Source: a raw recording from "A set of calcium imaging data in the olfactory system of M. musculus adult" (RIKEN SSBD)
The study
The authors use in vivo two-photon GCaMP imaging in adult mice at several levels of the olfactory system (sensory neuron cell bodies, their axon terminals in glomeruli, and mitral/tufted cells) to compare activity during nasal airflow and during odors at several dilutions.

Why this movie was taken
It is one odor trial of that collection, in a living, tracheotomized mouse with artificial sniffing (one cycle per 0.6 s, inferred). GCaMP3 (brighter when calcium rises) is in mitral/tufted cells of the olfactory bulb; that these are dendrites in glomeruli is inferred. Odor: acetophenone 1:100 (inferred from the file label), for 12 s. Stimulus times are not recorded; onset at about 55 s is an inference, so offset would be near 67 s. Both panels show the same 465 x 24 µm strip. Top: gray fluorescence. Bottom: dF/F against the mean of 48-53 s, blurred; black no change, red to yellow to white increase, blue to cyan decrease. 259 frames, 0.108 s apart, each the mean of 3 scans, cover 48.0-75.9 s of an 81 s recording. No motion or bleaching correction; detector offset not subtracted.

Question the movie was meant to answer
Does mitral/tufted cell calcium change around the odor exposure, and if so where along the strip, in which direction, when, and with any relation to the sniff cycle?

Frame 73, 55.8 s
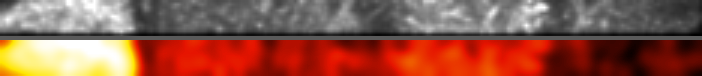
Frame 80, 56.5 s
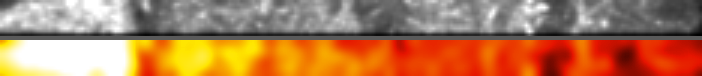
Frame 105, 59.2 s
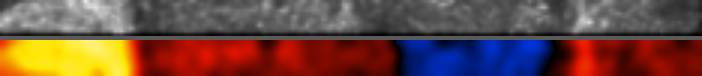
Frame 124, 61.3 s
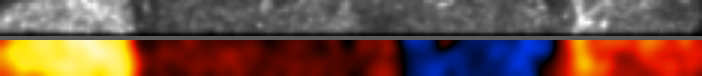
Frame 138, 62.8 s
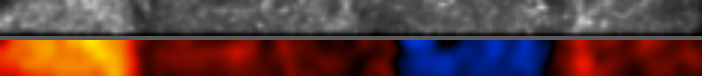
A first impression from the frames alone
Odor briefly excites an airflow-paced glomerular stretch, then suppresses it and nearly abolishes its sniff pulses. Seen: the dendrites pulse about 5% either way every 0.6 s before odor and jump to about 80% above reference on the first odor sniff. They cross below reference by 57.4 s and stay about 12-14% low with pulses of only 1-2%. Both neighbours are raised at the same time and the borders are sharp. Established: airflow alone can drive sensory neurons, and bulbar interneurons can inhibit mitral/tufted cells. Inference: either the sensory axons lose their airflow drive (adaptation or depolarization block after a strong first volley, antagonism, presynaptic inhibition), or postsynaptic inhibition is strong enough to hide it. The brief strong excitation makes self-limitation of the stretch's own input as plausible as lateral inhibition. If so, odor would replace an airflow signal within one glomerulus instead of adding to it.

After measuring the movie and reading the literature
Odor briefly excites, then mutes, a sniff-paced glomerulus
In all four trials examined, one patch of output-neuron dendrites in a mouse's smell centre that pulses at the sniff rate before odor fires strongly for the first one or two odor sniffs, then falls below its resting level with much weaker pulses, and takes about 4 to 6 seconds after odor to return; why is untested.

What cannot be decided comes first. These movies show output-neuron dendrites only. There is no sensory-axon signal, blocker, dilution series, blank or no-flow trial, so cause and airflow origin are untested.

What is seen, in 4 of 4 trials of one stretch, is clear. It is about 90 um wide, probably one glomerulus. Before odor it pulses at 1.67 Hz, the inferred sniff rate, by 4-5% either way, while adjacent stretches hardly pulse. The odor drives it to about +80%. It drops below rest by 57.3 s in the main trial (57.3-57.8 s in the three crossing times I can read) and stays there through the odor while neighbours are raised. Depth is 12.6% in the main trial and about 8% in the other three. The reader's near-abolished pulses hold only in the main trial; elsewhere a third to a half remains. Level and pulse return 4-6 s after the inferred offset, and 2.6-4.7 s after the right or left stretch has quietened.

Image movement does not explain it: shifts are at most 0.25 pixel and the adjacent stretch keeps its texture. Averaging three scans cannot selectively remove a 0.6 s rhythm. Light from neighbours cannot lower the mean, but matters otherwise. A final test showed that an extra dip at odor offset is graded from the border and disappears or shrinks after subtracting some neighbour signal, so I no longer use it. The surviving pulse appears earlier in three trials, but subtraction shrinks that shift and enlarges the pulse; the shift is provisional.

My preferred account, at 45%, is lost drive: sensory neurons adapt or block after a strong volley. It fits the initial excitation, the joint fall of level and pulse, and the outlasting of left and right activity. Several measurements do not favour it. Level and pulse do not covary within the odor period. The middle-left stretch mirrors the recovery (r -0.81 to -0.99, four windows), as inhibition would predict, although it is still +24 to +29% when this stretch has recovered. The stretch overshoots at the end, and suppression does not scale with the first transient. Inhibition therefore stays at 35%.

The source is probably Iwata et al. 2017, which I could not open; by recollection it reports sniff-driven oscillation and odor phase shifts. The nearest paper opened, PMC8059884, reports biphasic glomeruli and suppressed calcium accompanied by reduced glutamate, with sensory adaptation among its suggested causes. What remains is a clear, repeatable time course in one stretch: a new case of a known kind. Axon imaging in the same stretch, with blanks, no-flow trials and dilutions, would decide the cause.

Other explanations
1. Postsynaptic or interglomerular inhibition (35%). For: M1 is raised in odor, rises again at offset when FM is lowest, and falls as FM recovers (r -0.81 to -0.99, 4 windows). Against: M1 is still +24 to +29% gray at 71-73.5 s, when FM is already near zero, and r over odor plus recovery is only -0.31 to -0.60; left and right activity ends several seconds before FM recovers. A four-window correlation of two slow trends is weak evidence either way.
2. Presynaptic inhibition of sensory terminals (7%). For: lowers input and so mean and pulse. Against: CGP35348 left MT suppression in place (PMC8578712), in other glomeruli and odors.
3. Receptor-level inhibition (8%). For: inhibitory responses in sensory neurons are known (PMC7335155). Against: the same odor first excites strongly; agonism and block would need different kinetics.
4. Focus, motion, bleaching or display (under 3%). Against: adjacent stretch keeps its texture, FM recovers, 4 of 4 trials. FM's own texture change is also what loss of activity in some processes would give, but no axial measurement exists.
5. Indicator undershoot (about 2%). Against: depression is flat for about 9 s, and the left stretch has a larger response.
6. Light from neighbours. Cannot lower the mean, since neighbours are raised, but can produce the offset dip, part of the pulse loss and part of the apparent retiming.

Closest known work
Nearest opened: PMC8059884 (Moran 2021). Same: biphasic glomeruli (3.5% of responsive pairs in glutamate); suppressed MT calcium nearly always accompanies reduced glutamate, with sensory adaptation, receptor inhibition or less ET-cell drive offered as causes; inhalation coupling falls with concentration. Different: in the passages read, no stretch pulsing in clean air is followed through loss and slow return of its pulse.
PMC8578712 (opened): MT suppression survives GABA-B block; no airflow-pulse tracking in passages read.
PMC4585128 (opened): habituation after 30 s odor attributed to sensory adaptation; wide field, recovery over minutes.
PMC6597857 (opened): inhalation-linked suppression and occasional clean-air responses in MT cells; 0.25 Hz averages.
PMC11908152 (opened): excited and suppressed MT glomeruli explained by interglomerular inhibition; no airflow pulses in passages read.
PMC13116878 (opened): glomerulus-specific basal activity partly airflow-driven; not this sequence.
PMC7335155 (opened): antagonism and inhibitory responses in sensory neurons; mixtures.
PMC6666444 (Lecoq 2009): not open, known from citing papers. Iwata 2017: not open.
Left as new: only the time course in one stretch of a sniff-rate pulse being reduced by an odor that first excites it and returning seconds later.

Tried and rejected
Focus or motion as cause: not supported; axial position itself cannot be measured.
Repeated frames: none.
Averaging and projection: each frame averages 3 scans (0.108 s), about one fifth of a sniff cycle, the same before, during and after odor; it cannot selectively remove the pulse, and 9.3 frames/s does not alias 1.67 Hz (arithmetic). The excerpt starts at 48 s, so baseline is 5 s only, and ends at 75.9 s, so the overshoot is not followed. Display smoothing and tissue scatter can mix neighbours near the borders.
Offset dip as evidence against inhibition: withdrawn (graded from the border).
Graded mean-pulse link: not found within odor. The earlier overlapping-window correlations overstated the evidence.
Phase shift: stable as measured, reduced by neighbour subtraction; the true scatter fraction is unknown. Two-phasor fits were unstable.
Scaling with first transient: integrals 0.86, 1.25, 1.06, 0.98; the deepest suppression (26) had the smallest. No support, one dose, 4 trials.

